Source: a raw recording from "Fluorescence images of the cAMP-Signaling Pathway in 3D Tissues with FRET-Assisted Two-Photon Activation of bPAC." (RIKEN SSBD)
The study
The authors fuse the light-activated adenylyl cyclase bPAC to mTFP1, which absorbs two-photon light and passes the energy to bPAC by FRET. This tool, 2pabPAC, is meant to aim cAMP production at chosen cells in 3D tissue.

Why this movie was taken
It is a control, one of several trials with and without the tool. A live 3D cyst of MDCK dog kidney cells carries the PKA FRET sensor Booster-PKA but no 2pabPAC. Two-photon imaging, 1040 nm; mean of the 5 central z planes, 2 µm apart; 0.166 µm/pixel. Left: sensor brightness (grey). Right: smoothed acceptor/donor ratio over the baseline median, shaded by brightness, from blue (0.80) through cyan, green and yellow to red (1.35 or more); higher means more PKA activity. Three runs, separated by single black frames: 5 baseline frames (0-120 s), 20 after local two-photon stimulation (222-792 s), 10 after whole-field one-photon light, inferred blue (849-1119 s), all every 30 s. Light is inferred to fall in the pauses; exact times, doses and targets are unknown. No motion or bleaching correction, so bleaching can slowly shift the ratio.

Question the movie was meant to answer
Without 2pabPAC, does the PKA sensor ratio change after local two-photon or whole-field light, and if so where and when?

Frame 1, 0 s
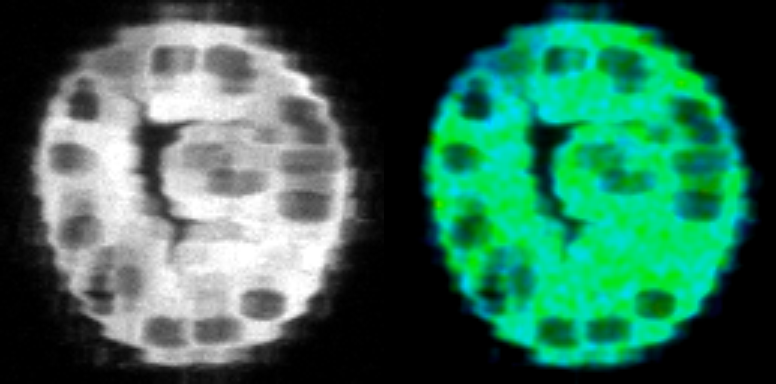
The MDCK cells form a polarised epithelial cyst, with basal sides facing the surrounding matrix and apical sides facing a narrow, branched lumen. The cytoplasm is bright with Booster-PKA while the nuclei stay dark, so the sensor is largely kept out of them, consistent with the "NES" (nuclear export signal) in the file name. Most nuclei sit near the outer, basal edge. A cell mass holding two nuclear shadows near the centre borders the slit, so the wall is probably thicker than one layer there, or is cut obliquely.

In such cells, adenylyl cyclases make cAMP, which frees PKA's catalytic subunits. PKA phosphorylates the sensor and raises its FRET ratio; phosphodiesterases and phosphatases reverse this. In other work, cAMP in MDCK cysts drives chloride and fluid secretion into the lumen (PMC3594167).

These cells lack 2pabPAC, so light should make no extra cAMP unless it stresses the cells or disturbs the sensor.

At this first baseline point, the cytoplasm is near its reference ratio almost throughout, with fine mottling that does not follow cell borders and is probably noise. Only a dim region at the basal edge, beyond the lumen's upper tip, reads about 2% low, and weak signal there could bias the ratio. No cell stands out as active. Because the ratio is normalised to baseline, this shows relative uniformity, not the absolute level of PKA activity.

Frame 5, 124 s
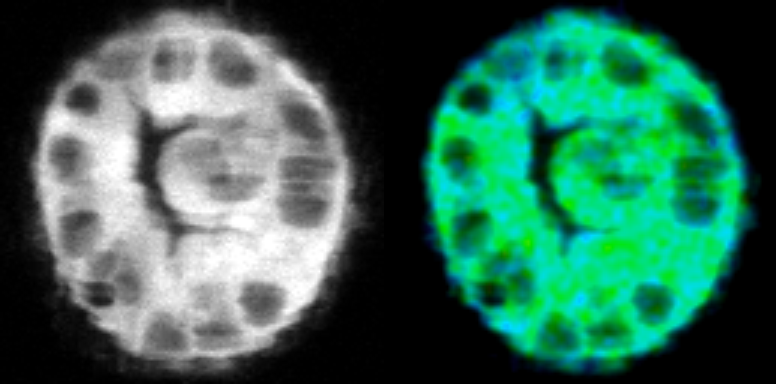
The cyst's PKA activity stays near rest through the baseline, before any deliberate stimulation. Cytoplasmic Booster-PKA remains near its reference ratio in every cell layer, and the patches that rise or fall move from frame to frame without filling a cell or spreading to neighbours. cAMP production and breakdown are therefore probably balanced, with no detectable PKA pulse. Averaged over the cyst, the ratio already slips by about 0.6% while the sensor dims by about 3%. This small decline starts before either light and fits bleaching by the imaging itself, although a slow fall in resting PKA activity could look the same. It also suggests that 1040 nm imaging alone does not noticeably activate PKA.

The dim region at the basal edge, beyond the lumen's upper tip, still reads slightly low.

The lumen neither swells nor closes. Narrow clefts flank the central cell mass, so it probably bulges into the lumen from the opposite wall. Small changes in nuclear outline look like slight movement or refocusing, not remodelling.

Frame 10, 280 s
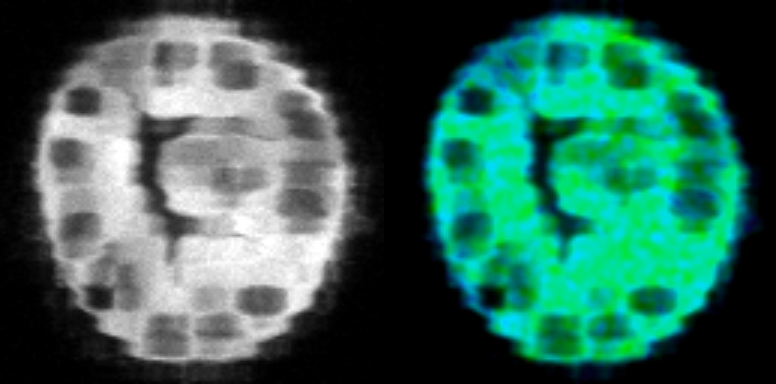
The cells do not raise PKA activity after the local two-photon light, whose pause has now passed. Across four post-stimulation time points, spanning about 90 s, Booster-PKA shows no cell or patch climbing lastingly above its neighbours and no rise spreading between cells. Without 2pabPAC, the light probably generates too little cAMP to detect. In cysts of the same study that carry 2pabPAC, the stimulated cell reads roughly 10-20% higher just after the pause and is still raised about two minutes later, so a response of that kind would show here. A brief one could have ended during the pause.

The cytoplasm instead reads 1-1.5% lower than during baseline. The first point after the pause falls where the baseline decline was already heading, and all sides of the cyst share it, so it is not a step caused by the light. Bleaching is a likely cause, although slight dephosphorylation is possible. The low-reading basal region beyond the lumen's upper tip was already low before the light, so it is not a response.

The clefts beside the central cells widen and narrow between successive frames as nuclear outlines become stepped, which suggests jitter during scanning, not fluid secretion.

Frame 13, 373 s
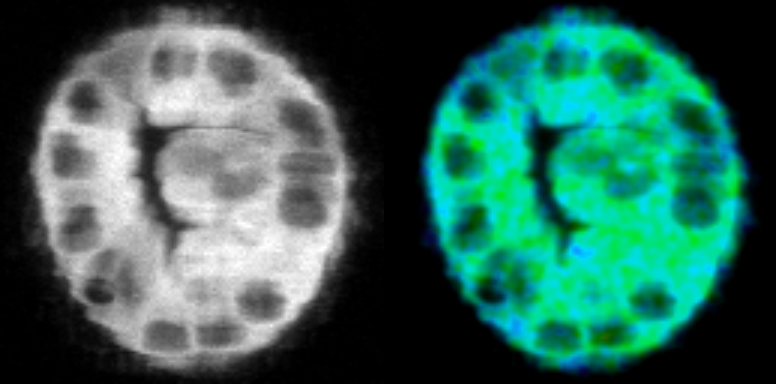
The cells still keep PKA activity near rest, about 180 s after the first post-stimulation time point. No cell or patch of Booster-PKA rises above its neighbours for more than a frame, and nothing spreads through the epithelium. That makes a delayed response, such as cAMP building up slowly or passing between cells, less likely too. Without 2pabPAC, phosphodiesterases and phosphatases are probably just holding the resting balance.

The slightly low reading in the cytoplasm deepens very gradually, to nearly 2% below baseline, while the sensor continues to dim. It is spread across the cyst, which fits bleaching better than a local loss of PKA activity, though the ratio alone cannot prove that.

The lumen shows no lasting swelling or collapse. The cleft above the central cells is now a thin line, but it also narrowed at 311 s and widened again at 342 s. Such reversals within about 30 s, with nuclear outlines shifting too, suggest motion during scanning more than secretion. The thin line also suggests that the facing cell surfaces lie nearly in contact there, consistent with the central cells bulging into the lumen.

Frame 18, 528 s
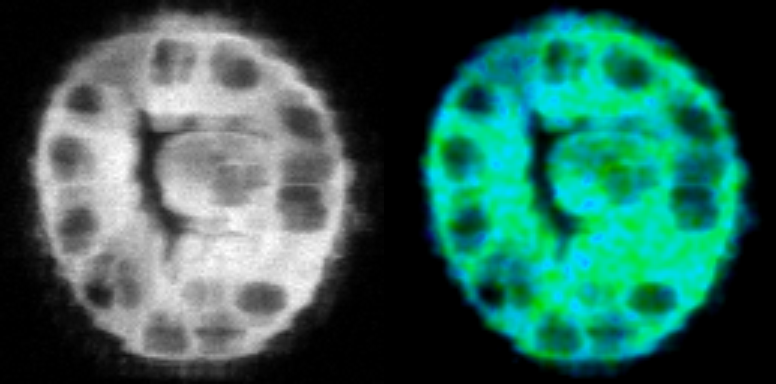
The cells hold PKA activity near rest through about 330 s after the first post-stimulation time point, so a slow-building response to the local two-photon light now looks unlikely. Booster-PKA in the cytoplasm reads about 2% below its baseline level, nearly flat over these frames, with no climb and no spread from one cell to the next. Without 2pabPAC, any cAMP made is probably too little, or broken down too quickly by phosphodiesterases, to shift the sensor.

The central cells' dim nuclear region reads about 1-2% above the cytoplasm at 466, 497 and 528 s, in patches that move. It had a similar offset in the baseline, so the local light did not cause it. Since the sensor is scarce there, weak signal and noise are likelier than local PKA activation.

The clefts flanking these cells again narrow and widen without a trend. By 528 s the upper one is broad but partly grey, as if image planes had shifted before averaging, so it does not show fluid entering the lumen.

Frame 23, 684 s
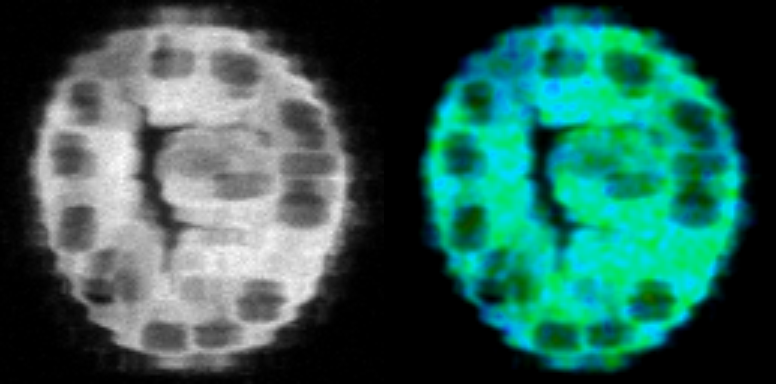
The cells still hold PKA activity near rest about 480 s after the first post-stimulation time point, so neither a prompt nor a slow response to the local two-photon light has appeared. Booster-PKA in the cytoplasm reads about 2.5% below its baseline level across the wall, slightly lower than at 528 s, and the sensor is about 14% dimmer than at the start. A drift this shallow, with no cell of origin and no spread, still fits bleaching better than PKA being switched off.

The central cells' dim nuclear region reads high again in places at 560 s, then falls back by 591 s and stays unremarkable. This supports noise where sensor is scarce over local activation. The two nuclear shadows there remain separate, most clearly at 622 and 684 s, so the bulge probably holds at least two cells. Their outlines change with scanning motion and do not indicate division.

The lumen keeps its overall shape, with no sign of net fluid secretion.

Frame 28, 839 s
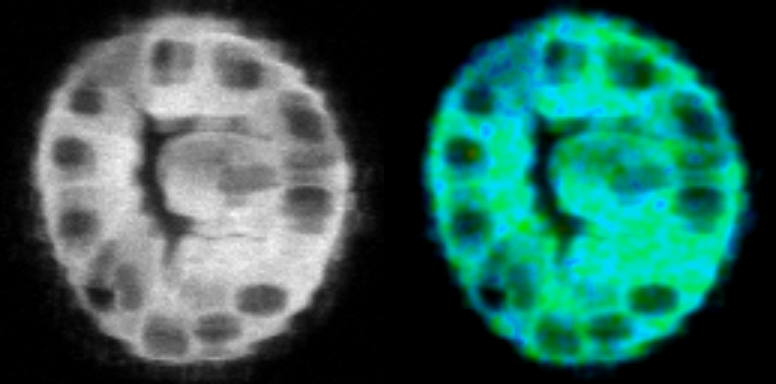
The cells still keep PKA activity near rest at the first time point after the whole-field light, inferred to have fallen in the pause before this frame. Booster-PKA in the cytoplasm stays within about half a percent of its level before the pause, about 2.5-3% below baseline. In cysts carrying 2pabPAC, the whole wall reads about 15-20% higher at this stage. This suggests that cells without the tool make too little cAMP in response to this light to engage PKA detectably. It also argues against a large light-induced disturbance of the sensor itself. One time point cannot exclude a slower rise.

The final time points of the local-stimulation run show no rise either, only the same shallow decline. The small high spot in one basal nucleus lies where sensor is scarce, and a similar spot appeared in that nucleus at 93 s, before either light, so it is probably noise. The basal region beyond the lumen's upper tip still reads low, as it did before either light.

At 715-777 s, the cyst's outline is smoother and the bulging cells and lumen hold their shape. The upper cleft then looks wider as jitter returns, which is not evidence of secretion.

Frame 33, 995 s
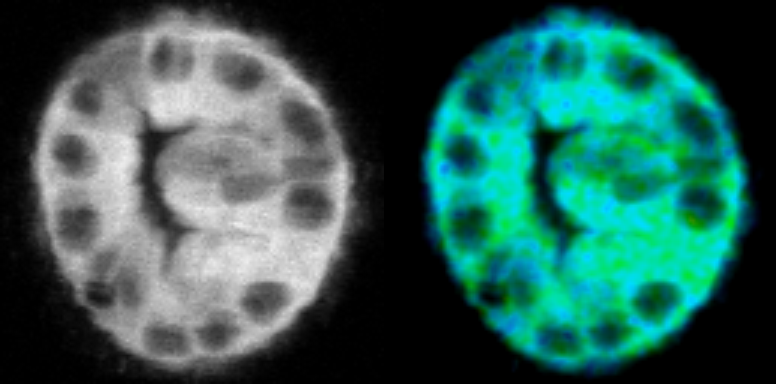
The cells keep PKA activity near rest for about 150 s after the first time point following whole-field light, which makes the slower rise left open at 839 s unlikely. Booster-PKA in the cytoplasm holds about 3% below its baseline level on both sides of the lumen, and no cell climbs or passes a rise to its neighbours. In other work, bPAC raises cAMP rapidly in blue light (PMC8522238), so this interval should cover a strong response. Without 2pabPAC, the cells' own cyclases probably do not respond detectably to this light. The cytoplasm may be a touch lower by 995 s, but bleaching could explain that.

The high spot in the basal nucleus at 839 s is gone by 870 s, and another appears in a different nucleus at 995 s, supporting noise where sensor is scarce.

The lower nucleus of the bulging cells now tapers toward the basal wall behind it, where the gap was previously filled by bright cytoplasm. The nucleus may be shifting within its cell, but a slow drift of the image planes could expose it in the same way. The upper cleft is already thin at 870 s, and from 901 s the cyst's outline smooths while the main lumen keeps its width, so there is no sign of net fluid secretion.

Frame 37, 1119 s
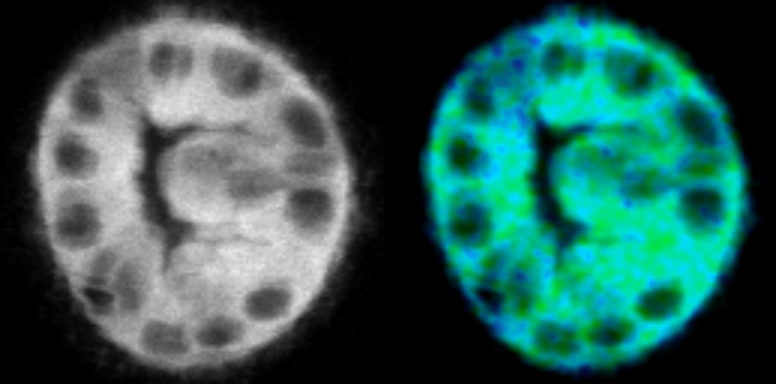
The cells end the recording with PKA activity still near rest, 270 s after the first time point following whole-field light, so neither light exposure has produced a detectable response. Booster-PKA in the cytoplasm ends about 3% below its baseline level around the whole wall. Small highs, such as the one at the basal edge at 1026 s, are gone by the next frame, and the nuclear spot from 995 s has also vanished, again pointing to noise. The slight lowering has deepened slowly across the recording, while the sensor has lost about a fifth of its brightness. That parallel makes bleaching its likeliest cause, without excluding a slow fall in PKA activity.

Without 2pabPAC, resting cAMP turnover probably continues undisturbed. This makes light alone an unlikely cause of a large PKA rise in cells carrying the tool. However, this cyst never receives a known cAMP stimulus, so the movie itself does not show how small a rise its sensor could report.

The lower nucleus in the bulge still tapers toward the basal wall. The lumen's cross-section is up to about 10% larger in the last frame than over the rest of this run. One such frame, with nuclei also changing outline, could reflect a shift of the image planes and is weak evidence for secretion.

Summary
MDCK cells form a polarised cyst around a narrow, branched lumen, with a cell mass probably bulging in from one wall. In such cells, adenylyl cyclases make cAMP, which activates PKA. Phosphodiesterases degrade cAMP, and phosphatases reverse PKA's phosphorylation of the sensor. Cytoplasmic Booster-PKA reports the resulting balance.

From 0 to 124 s, PKA activity stayed near rest in every layer. After local two-photon light (222-792 s by the run schedule; the frame labels run up to about 36 s early here), no cell rose lastingly above its neighbours and no wave spread. Confluent MDCK sheets can pass prostaglandin-driven PKA activation outward from single cells (PMC10945702); no such spread appeared here. After whole-field light (849-1119 s by the run schedule), the cells again stayed near rest.

The cytoplasm's ratio declined slowly throughout, about 0.6% within the baseline and 3% by the end, without a local origin. The sensor lost about a fifth of its brightness in parallel, which supports bleaching, although a slow fall in PKA activity remains possible. Brief highs, mostly in sensor-poor nuclei, are probably noise. The lumen neither swelled strongly nor collapsed. Changes of a few percent cannot be separated from image-plane drift, so slight secretion is not excluded.

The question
Without 2pabPAC, I saw no light-linked PKA rise after either exposure, locally or across the cyst. The frames at 280, 373, 528 and 684 s show this for two-photon light; those at 839, 995 and 1119 s show it for whole-field light. The small cyst-wide lowering began before any light and continued across the first pause at its earlier pace, so it is not a light-triggered step. After the second pause the average ratio was within about half a percent of its previous level.

Two cysts carrying 2pabPAC, measured in the same way, show what a response looks like: a rise of about 10-20% around the stimulated cell, fading over minutes, then about 15-20% across the wall after whole-field light. Two other control recordings, one apparently of this same cyst, also showed no rise.

The movie answers mostly: clearly against a large, lasting rise, but not against brief activation during the pauses or a very small change. Exact light doses and targets are unknown, and this cyst itself received no positive cAMP stimulus.

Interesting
1. The basal region beyond the lumen's upper tip is dim and reads low from the start. It could be a cell with lower resting PKA activity, or simply weak sensor signal biasing the ratio (more likely; low confidence in biology). Forskolin, a PKA inhibitor and a phosphorylation-dead sensor would separate these.

2. The central cells bulge into the lumen and keep facing surfaces close to their neighbours. They could reflect incomplete lumen clearing, as when MDCK cysts fail to remove inner cells by apoptosis (PMC4632301), or an oblique cut through the wall (moderate confidence in the bulge, low in its cause). One of their nuclei comes to taper toward the basal wall late in the movie, by movement or plane drift. Full z-stacks with apical, junctional and cell-death markers, followed for days, would tell.

3. A small pocket near the basal edge, beside a nucleus at the lower end of the cyst, is darker than most nuclei from the first frame to the last. It could be a vacuole, a tiny second lumen or a well-excluded nucleus (low confidence). DNA, membrane and apical markers would distinguish them.

4. The slow ratio decline is not in fixed proportion to dimming between recordings: one control fell about 4% with 7% dimming, while the apparent repeat of this cyst fell about 11% with 26% dimming. Bleaching may therefore not be the whole cause, and resting PKA activity could also be settling (low confidence). Repeats at different imaging rates, with a phosphorylation-dead sensor, would tell.

